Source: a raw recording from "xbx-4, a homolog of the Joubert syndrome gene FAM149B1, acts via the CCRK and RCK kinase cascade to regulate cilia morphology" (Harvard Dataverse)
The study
The authors film GFP-tagged XBX-4, the worm homolog of the Joubert syndrome protein FAM149B1, in sensory cilia of live wild-type worms and dyf-18 mutants (DYF-18 is the worm CCRK kinase). The deposit covers amphid, phasmid and AWA cilia, with kymographs and particle velocities.

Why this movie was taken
It is one of many recordings collected to look for XBX-4 movement in cilia. All recordings were deposited, including ones filed as not moving or discarded, so movement should not be assumed. This one shows the head of a dyf-18 mutant at the amphid cilia. Grey is XBX-4::GFP (488 nm), expressed from the xbx-4 promoter (promoter and tag order inferred from the file name); dendrites and tissue autofluorescence may also appear. Single plane, full field 512 x 512 px, 0.133 µm per pixel; 304 frames, 0.301 s apart, 0 to 91.1 s. No stimulus is recorded; age, immobilisation and body orientation are unknown. Light smoothing, fixed contrast, gamma 0.5 (brightest spots may clip), no bleach correction. The stack was probably motion-aligned, so shifting black edges and whole-image jumps or rotations may be artefacts.

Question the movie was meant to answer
In a dyf-18 mutant, where is XBX-4::GFP in the amphid cilia, and do any particles move along them, and if so how?

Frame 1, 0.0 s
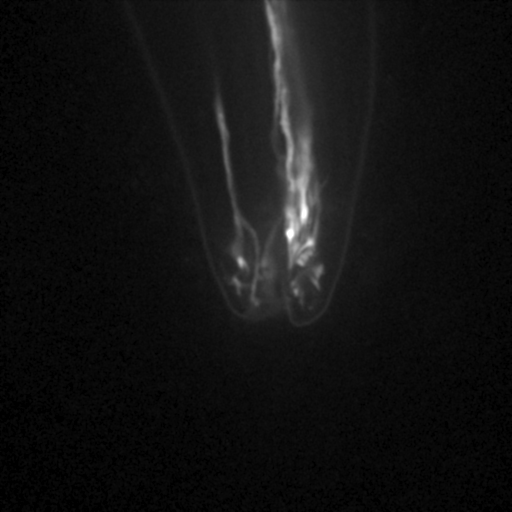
This is the head of a living worm, nose tip down, where amphid sensory neurons send bundled dendrites forward from cell bodies lying farther back. Each dendrite ends in one or two cilia, built on a modified basal body and transition zone, that sense the environment. In wild-type cilia, kinesin-II and OSM-3 carry intraflagellar transport (IFT) trains outward along microtubules and dynein-2 returns them, at roughly 0.5 to 1.3 µm/s. DYF-18/CCRK and the related kinase DYF-5 help control cilium length and this motor traffic, so the recording asks where XBX-4 sits without DYF-18 and whether it travels along the cilia.

XBX-4::GFP is abundant in the neurons, filling one thick dendrite bundle and a slimmer process on the opposite side that forks near the nose. It is brightest in swellings at the far ends of the bundled dendrites, probably around the ciliary bases, with short strands and patches farther toward the nose. Some of those may be amphid cilia, others endings of other sensory neurons. Accumulation at the base could reflect protein waiting to enter, or simply overlapping, thicker endings. Dendritic signal shows that XBX-4 is not confined to cilia; one frame cannot show transport.

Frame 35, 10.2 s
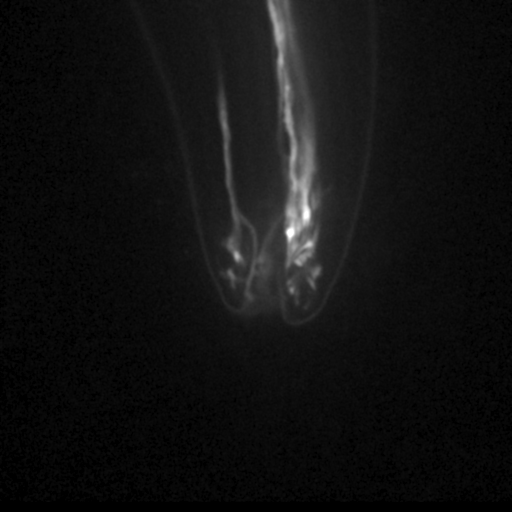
The amphid neurons keep XBX-4::GFP in essentially the same places over these ten seconds. The two brightest dendrite-end swellings persist at nearly the same brightness, as do the short strands and patches nearer the nose. This favours a stable or continually replenished pool at the presumed ciliary bases over a passing cluster, although steady signal cannot show whether individual molecules exchange.

The head turns twice. The nose swings sideways by about 0.4 µm in the first three seconds, the head is then still for about six seconds, and a second turn of about a degree comes just before 10.2 s. The swelling behind the bright ending on the slimmer side brightens only with that second turn, so tissue is probably tilting through the focal plane, rather than XBX-4 redistributing. Part of the turn could also come from image alignment.

No particle can be followed along a strand during the still period, when a train moving at wild-type speed would advance 0.15–0.4 µm per frame. A dim or crowded train could still be missed.

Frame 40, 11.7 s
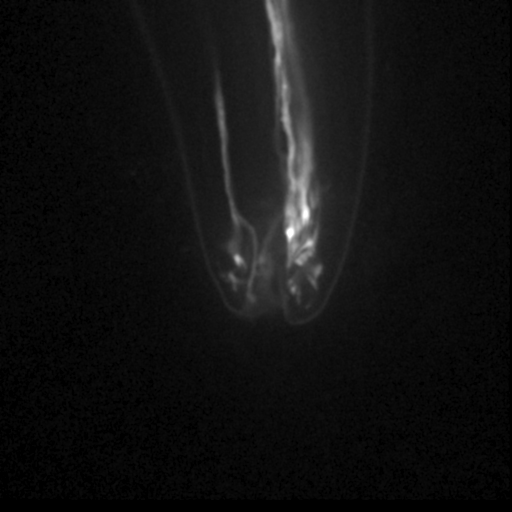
The amphid neurons hold their XBX-4::GFP in place while the worm's head turns partly back. On the slimmer side, the dim swelling behind the bright ending, which had grown clearer earlier, fades over roughly a second, by about 11 s. The bright ending itself persists, displaced about 0.4 µm toward the nose tip along with its neighbours. Because the same swelling brightens and then dims as the tissue moves, this supports the earlier reading that it drifts through the focal plane, rather than gaining and losing XBX-4.

In the thick bundle, the two brightest dendrite-end swellings and the oblique strands beyond them stay put relative to one another, consistent with a retained pool at the presumed ciliary bases. Wild-type-speed IFT would carry a train roughly 0.15–0.4 µm between successive frames, yet no distinct particle advances along any strand here. Dim trains could still be hidden by the bright, overlapping endings, so this does not show that transport has stopped without DYF-18.

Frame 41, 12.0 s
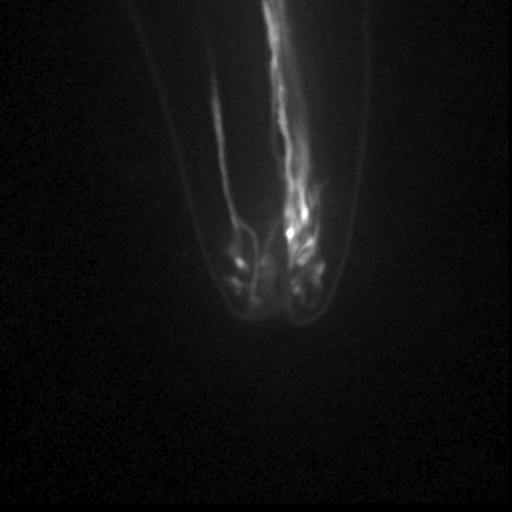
The worm's head turns by about two degrees within a third of a second, carrying its amphid neurons along. The dendrites farther back and the endings near the nose swing about half a micrometre in opposite directions, with the bright swellings near the pivot. Many strands and patches look softer in this frame, which a turn this fast could cause by motion blur. One thin oblique process on the outer side of the thick bundle nevertheless grows clearer, so some real tilt through the focal plane is also likely. In-plane alignment could produce some of the turn.

XBX-4 itself shows no clear redistribution. The two brightest dendrite-end swellings keep their brightness and spacing. The bright ending on the slimmer side moves about 0.4 µm toward the nose, an IFT-sized step, but the fork behind it moves just as far, pointing to tissue motion rather than transport. No separate particle advances along a strand, and a single interval like this could not reveal a dim train.

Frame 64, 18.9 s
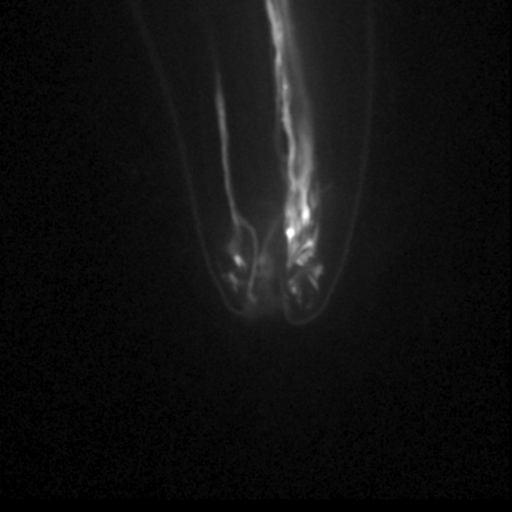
The worm's head finishes its turn and then swings back, so the amphid neurons end close to where they stood before it. The turn peaks at nearly three degrees at about 12.5 s and is largely undone by 14 s. The strands and patches sharpen again as soon as the fast movement ends, so their softness was mostly motion blur. The thin oblique process on the outer side of the thick bundle is clearest around 12.5 s and fades again as the head returns, which fits a neurite tilting briefly into the focal plane. The crossing strands near the nose could be cilia, but their identity remains uncertain.

The two brightest dendrite-end swellings hold their place and brightness, extending the evidence for a retained or steadily replenished pool. A small bead of XBX-4 along the thick bundle also stays put relative to its dendrite for about seven seconds, so it is not a steadily moving carrier. No particle is seen advancing along a strand while the head is quiet, although dim trains in crowded strands remain possible.

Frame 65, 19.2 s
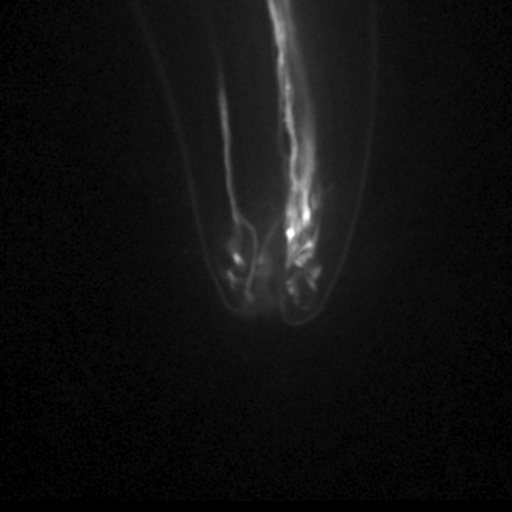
The worm's head turns by just over a degree within a third of a second, and the amphid neurons turn with it. The dendrites farther back and the nose tip swing in opposite directions by 0.3–0.4 µm each, while the brightest dendrite-end swellings stay nearly fixed as the pivot. A small flexing of the nose could do this, but the body outline turns almost rigidly too, so leftover rotation from image alignment is equally plausible.

XBX-4 keeps its distribution. The two bright swellings hold their spacing and brightness, and the bead along the thick bundle stays with its dendrite. On the slimmer side, the bright ending shifts about 0.2 µm away from the nose tip, a distance retrograde IFT could cover, but the fork behind it shifts equally. Strands beyond the swellings keep their pattern, with little sign of a focus change. No separate XBX-4 particle can be distinguished from this shared motion, leaving transport without DYF-18 unresolved.

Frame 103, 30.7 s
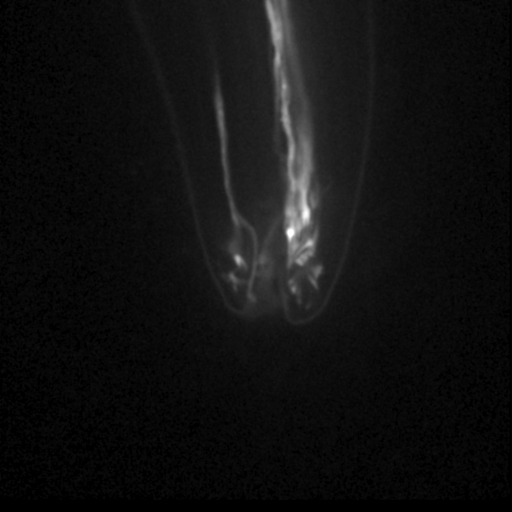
The worm's head turns sharply once while its amphid neurons keep XBX-4 where it was. The turn at 19.2 s recovers within about a second and a half, and the head is then nearly still until about 26.5 s. At about 27.4 s it turns again the same way, by more than two degrees and farther than before, then returns in steps by about 30 s. The net change is that the dendrites farther back and the nose have swung 0.3–0.5 µm in opposite directions around the bright swellings. The body settles back each time to nearly the same posture, as small flexes against a fixed mount would produce, although alignment error could add to it.

The two brightest dendrite-end swellings keep their spacing and brightness, and the bead in the thick bundle stays with its dendrite. A bead that has barely moved for some eighteen seconds is more likely a local thickening or anchored pool than moving cargo. The six quiet seconds are a good test for transport, yet no XBX-4 particle can be traced along the dendrites, the forked branch or the oblique strands.

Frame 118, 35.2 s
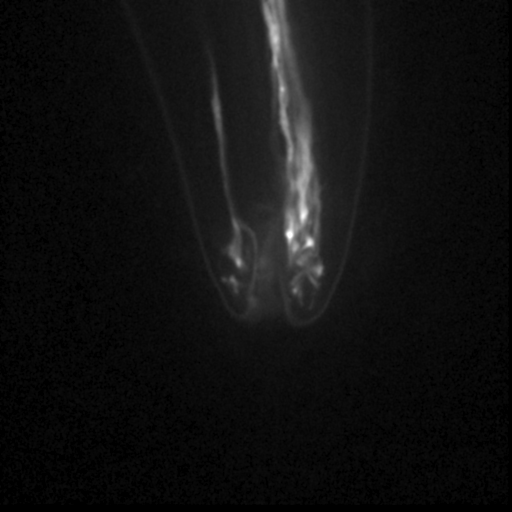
The worm's head tilts again, bringing a different set of amphid dendrite endings into focus. The neurons look almost unchanged until about 33 s. Over the next two seconds, fine strands along the outer side of the thick bundle sharpen, and a third compact XBX-4 swelling brightens just beyond the two familiar ones, where a dim patch already lay. On the opposite side, the swelling between the fork and the bright ending fills in, while the forked branch toward the nose fades. Such simultaneous changes in separate neurites point to tissue moving through the focal plane, not XBX-4 delivery.

The third swelling suggests that XBX-4 accumulates at several dendrite endings, probably near different ciliary bases, and that one plane samples only some of them. The two original swellings stay in place, slightly softer, and the bead stays with its dendrite. The strands nearer the nose rearrange as focus shifts, so an advancing particle cannot be distinguished, and transport without DYF-18 remains unresolved.

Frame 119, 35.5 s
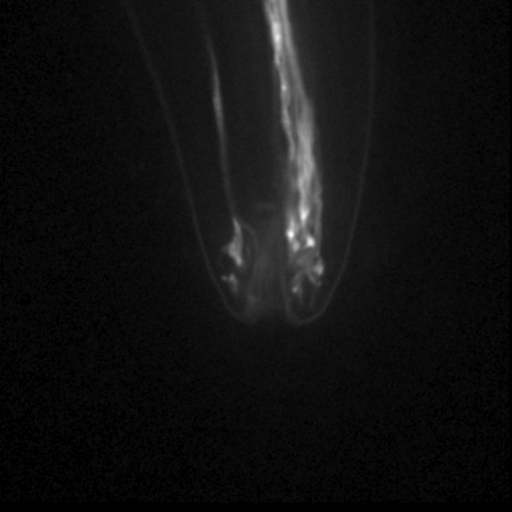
The worm's head takes the largest step of its tilt through the focal plane, continuing the change that began at about 33 s, and the amphid neurons show no separate redistribution of XBX-4. On the slimmer side, the swelling behind the bright ending fills in further while the ending itself dims and the forked branch fades again. XBX-4 could in principle spread from the ending into the swelling, but in the same third of a second the front one of the two familiar bundle swellings loses about a fifth of its signal and the hind one about a tenth, the crossing strands near the nose soften, and a faint band across the midline, probably tissue around the mouth or front of the pharynx, becomes clearer. A shared focus change explains all of this more simply.

The third swelling keeps its brightness, and all three swellings and the bead stay in register with their dendrites, so the third is probably another stable ending pool lying at a slightly different depth. No particle advances along a strand, though the softened strands would hide a dim IFT train.

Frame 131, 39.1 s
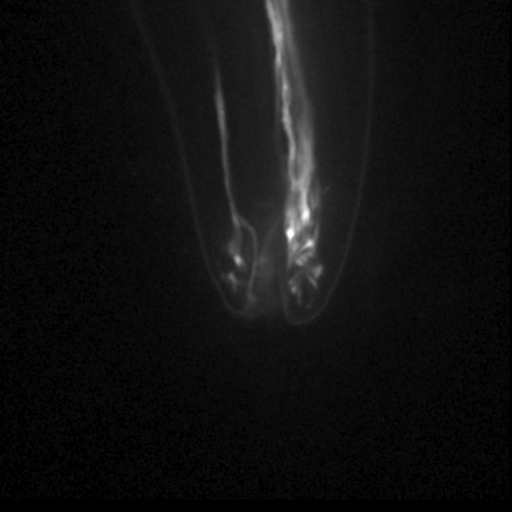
The worm's head tilts back, returning the amphid neurons close to the focal level seen before 33 s. The reversal is gradual at first and fastest between about 38.5 and 39.1 s. On the slimmer side, the swelling behind the bright ending fades, the ending becomes a compact spot again, and the forked branch sharpens. That branch brightens along its length rather than filling from the fork, so it is coming into focus, not being loaded with XBX-4.

In the thick bundle, the third swelling dims while short crossing strands beyond it sharpen, and the thin oblique process reappears. This reversal in separate neurites strengthens the view that XBX-4 pools are fixed and sampled by a moving plane. The two original swellings regain their brightness, and the bead keeps its place, though less distinct.

The forked branch runs roughly 12 µm toward the nose, about the whole distance from amphid transition zones to the nose tip in wild type, 9–13 µm (PMC3965213). It may include dendrite or belong to another neuron, but loss of dyf-18 is known to elongate cilia (PMC9391949), so an overlong amphid cilium cannot be excluded. No particle advances along it, but it is sharp too briefly here to exclude IFT.

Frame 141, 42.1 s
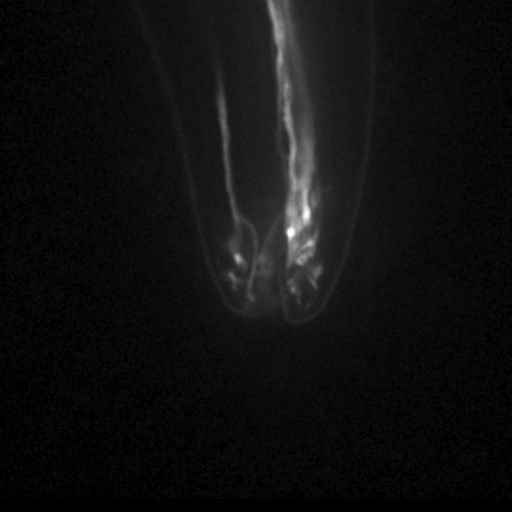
The worm's head turns by just over a degree at about 40 s and swings most of the way back by 42 s, drifting slightly through the focal plane while the amphid pools of XBX-4 stay in place. On the slimmer side, the fork and the bright ending retreat together by about half a micrometre or more before recovering, so this is tissue motion, not retrograde IFT. From about 41 s, a thin process grows a little clearer as it arches from the inner edge of the thick bundle toward the midline.

The arch and the forked branch on the slimmer side, which ends in a small bead close to the nose, both leave the amphid endings. They might belong to another bilateral class, perhaps labial or cephalic neurons, but a published summary places xbx-4 expression in dye-filling amphid and phasmid neurons (PMC13126320), so unusual amphid endings remain possible.

The two brightest swellings keep their brightness and spacing, while the third swelling dims further, as focus drift predicts. The terminal bead sharpens in place, with no particle seen travelling down the branch to form it.

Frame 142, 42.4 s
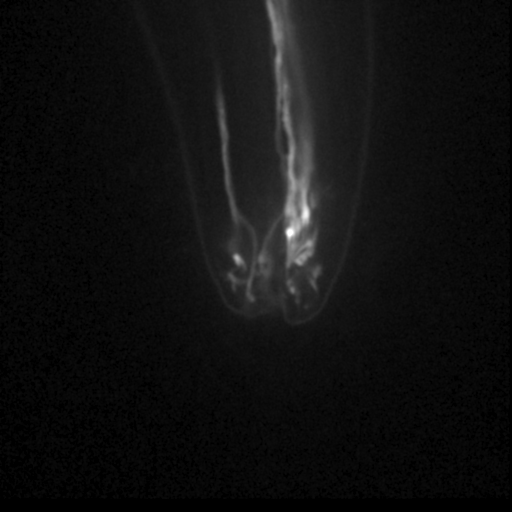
The worm's head tilts abruptly within a third of a second, bringing neurites along the inner side of the thick bundle into focus. The arching process becomes a clearer, continuous line from the bundle to a granular patch near the midline. Farther back, a thin process separates from the bundle's inner edge and rejoins it several micrometres behind the bright swellings. It could be the same neurite farther back, but the crowded bundle hides any connection. The bundle's outer, hazier side dims, the hind bright swelling loses about a tenth of its signal and the third swelling about a quarter, and patches nearer the nose change shape, as a shared focus change predicts.

The clearer arch supports a separate dendrite or process outside the main bundle, although it fades into the midline patch well short of the nose, so its match to the opposite branch is incomplete. The whole arch sharpened at once, too fast and too evenly for IFT to have filled it with XBX-4. The two bright swellings keep their spacing, the front one keeps its brightness, and no particle separates from the tissue motion.

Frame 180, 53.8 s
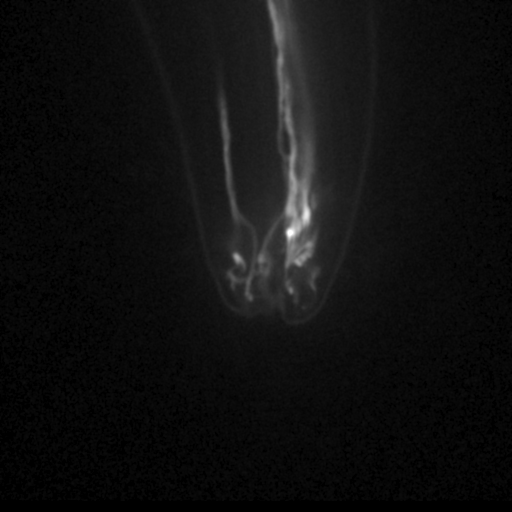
The worm's head completes its tilt in the first third of a second of this interval, and the amphid neurons then keep XBX-4 in the same pools. At 42.7 s the hind bright swelling, the third swelling and the outer haze of the thick bundle dim again while the arching process brightens, and a thin line becomes visible running from where the oblique strands meet to a small bead near the nose. At about 46.4 s the hind swelling recovers part of its signal in a single step. Changes this sudden in several neurites together are shifts of focus, not XBX-4 leaving or arriving.

The arching process and the thin side loop persist for the rest of the interval, which supports their being stable neurites that contain XBX-4, rather than streaks of passing cargo. The two bright dendrite-end swellings hold their spacing and remain the strongest sites, consistent with retention or steady replenishment near the presumed ciliary bases. Small turns of about a degree near 52 and 54 s move everything together. No particle can be followed along any process, although dim trains in crowded strands could be missed.

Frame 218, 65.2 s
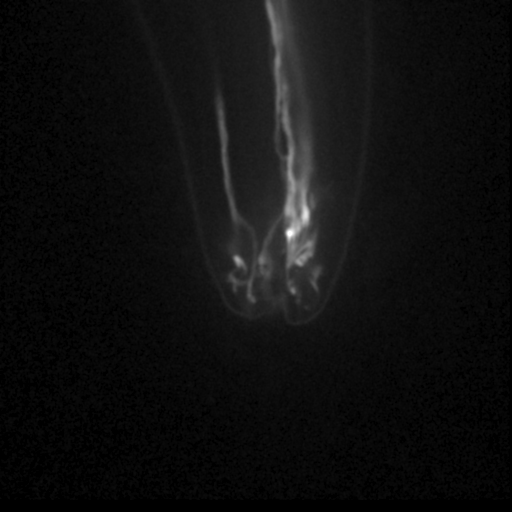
The amphid neurons keep XBX-4::GFP in the same pools while the head makes several small turns. The one under way at 53.8 s is over within about a second, another of about a degree lasts from about 57.5 to 60 s, and the head then settles. By the end, the dendrites farther back and the nose tip have swung about 0.3 µm in opposite directions, with the bright swellings near the pivot. Slight flexing or residual alignment error could produce this.

The two swellings keep their spacing and remain the strongest sites. The side loop, arching process and midline patch also persist, reinforcing the reading of stable, XBX-4-containing neurites rather than passing cargo.

Just beyond the swellings, several oblique strands, about 2–4 µm long in this plane, run forward and converge toward the bundle's inner edge. That is how amphid channel cilia would gather on their way to the pore, so the strands are good candidates for cilia and would place some XBX-4 inside them. Tilted cilia would be cut short by the focal plane, so this is not a measure of their length without DYF-18. No particle can be traced along the strands at a third of a second per frame, but dim trains could still be missed.

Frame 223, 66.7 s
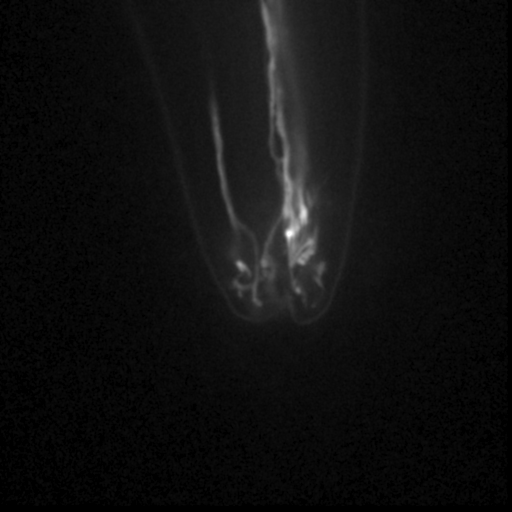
The worm's nose flexes sideways, mostly after about 66 s, and the amphid neurons carry their XBX-4 pools along. The endings near the nose shift roughly 0.6–0.8 µm, about as far as dendrites much farther from the pivot near the bright swellings. Rigid rotation would move the distant dendrites more, so real bending now fits better than alignment error alone. On the slimmer side, the fork and bright ending both move about 0.7 µm toward the nose, so their shift is tissue motion, not anterograde IFT.

The side loop opens slightly, and its thin process seems to continue along the bundle's inner edge beyond the rejoining point. This modestly supports the earlier idea that it feeds the arching process, though the connection remains hidden.

The swellings and oblique strands keep their XBX-4. A sharp speck beside the slim dendrite lasts one frame, more likely detector noise than cargo. No particle can be tracked, leaving IFT without DYF-18 unresolved.

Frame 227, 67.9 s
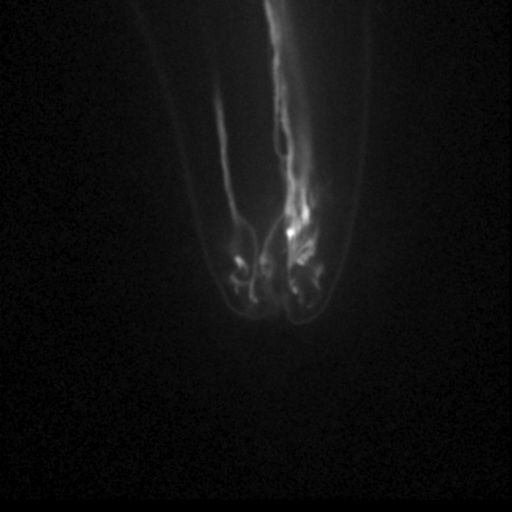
The worm's nose flexes back over about a second, largely undoing its previous bend, and the amphid neurons carry their XBX-4 pools with it. On the slimmer side, the fork and the bright ending both retreat 0.5–0.7 µm from the nose tip, while dendrites farther back swing about half a micrometre. The ending's apparent speed, about 0.5 µm/s, would be plausible for retrograde IFT, but the fork's matching shift identifies it as tissue motion. The front turns more than the rear, again favouring bending over residual alignment error alone.

The two brightest swellings, near the pivot, keep their spacing and relative brightness. The oblique strands beyond them keep their pattern through the reversal, so they are stable XBX-4-containing structures, probably cilia, rather than passing trains. At these short intervals, a bright train moving at wild-type speed might be followed along them, but none separates from its neighbours. Dim trains, or any in crowded strands, could still be missed without DYF-18.

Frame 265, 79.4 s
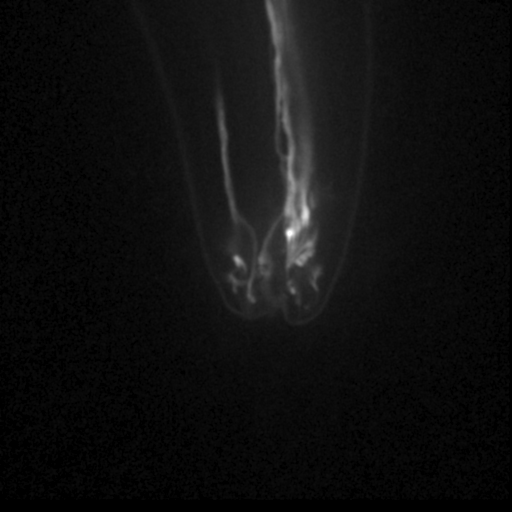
The worm's nose flexes once more, and the amphid neurons carry their XBX-4::GFP pools with it. From about 70.5 to 73 s the head turns by nearly three degrees and returns. The fork and the bright ending on the slimmer side move 0.7–0.9 µm toward the nose together and come back, so this is tissue motion, not anterograde IFT. During the turn the brightest swelling dims by about a sixth while the third swelling and the arching process brighten, then all recover: a reversible focus change rather than XBX-4 leaving and returning. A smaller turn the other way follows at about 77 s.

The two swellings keep their spacing, and the oblique strands beyond them hold their converging arrangement through the flex. Their persistence supports a lasting XBX-4 presence in these probable cilia, although a steady pattern could still hide molecules exchanging.

By the end the swellings and the slim dendrite are dimmer by a few to ten per cent, part of a slow loss of signal across the whole field, so bleaching is more likely than XBX-4 leaving. No particle can be traced along a strand in the quiet stretches, though dim trains remain possible.

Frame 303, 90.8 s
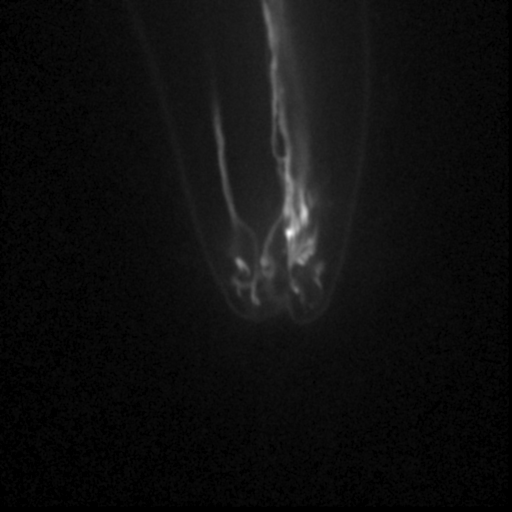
The worm's head is quiet for about ten seconds, then its nose flexes again at about 90 s, and the amphid neurons keep XBX-4::GFP in the same pools to the end of this interval. Dendrites farther back and endings near the nose shift about 0.5 µm in opposite directions, and the nose turns somewhat more than the rear, favouring a slight bend over rigid alignment error alone.

The side loop opens more clearly and the arching process brightens, while the far part of the slim dendrite and the stretch just beyond its fork fade. Both bright swellings also dim slightly at that moment. Gains and losses that coincide with the flex point to tilt, on top of slow bleaching, rather than XBX-4 leaving.

Overall, this dyf-18 mutant holds XBX-4 in dendrites, at swellings probably near ciliary bases, and in oblique strands that are probably cilia. DYF-18 therefore seems not to be essential for XBX-4 to reach the dendrite endings. Followed at every frame along the clearest dendrites, the forked branch, the arch and one oblique strand, XBX-4 shows no sloping track, so isolated trains clearly brighter than their surroundings, by roughly 15% or more, are unlikely there. Dim, frequent or crowded trains remain possible.

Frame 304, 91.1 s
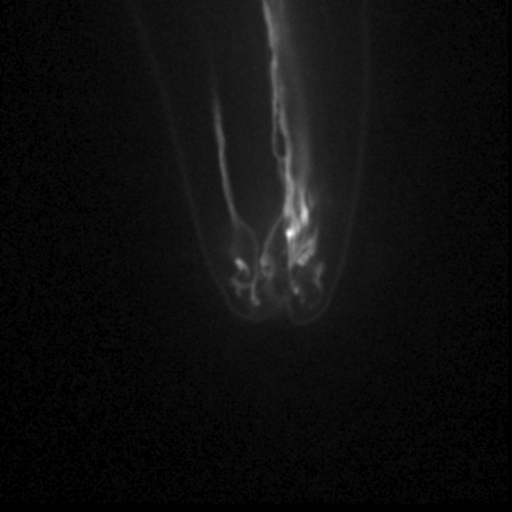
The worm's head is almost still in this last third of a second, and the amphid neurons keep XBX-4::GFP in the same pools. The fork, the bright ending and the two dendrite-end swellings stay within about a pixel of their places, well under the half-micrometre swings seen during flexing. The oblique strands beyond the swellings still converge toward the inner edge of the bundle, no sharper than a moment before, so this step adds no sign of XBX-4 entering or leaving them.

The brightest swelling shows no further dimming, so its earlier drop remains weak evidence for protein loss. The lasting strands still suggest a group of neighbouring cilia containing XBX-4, though without a ciliary marker they are not identified. A wild-type-speed train would move only about 0.15–0.4 µm here, and none is distinguishable, so this pair alone says little about IFT without DYF-18.

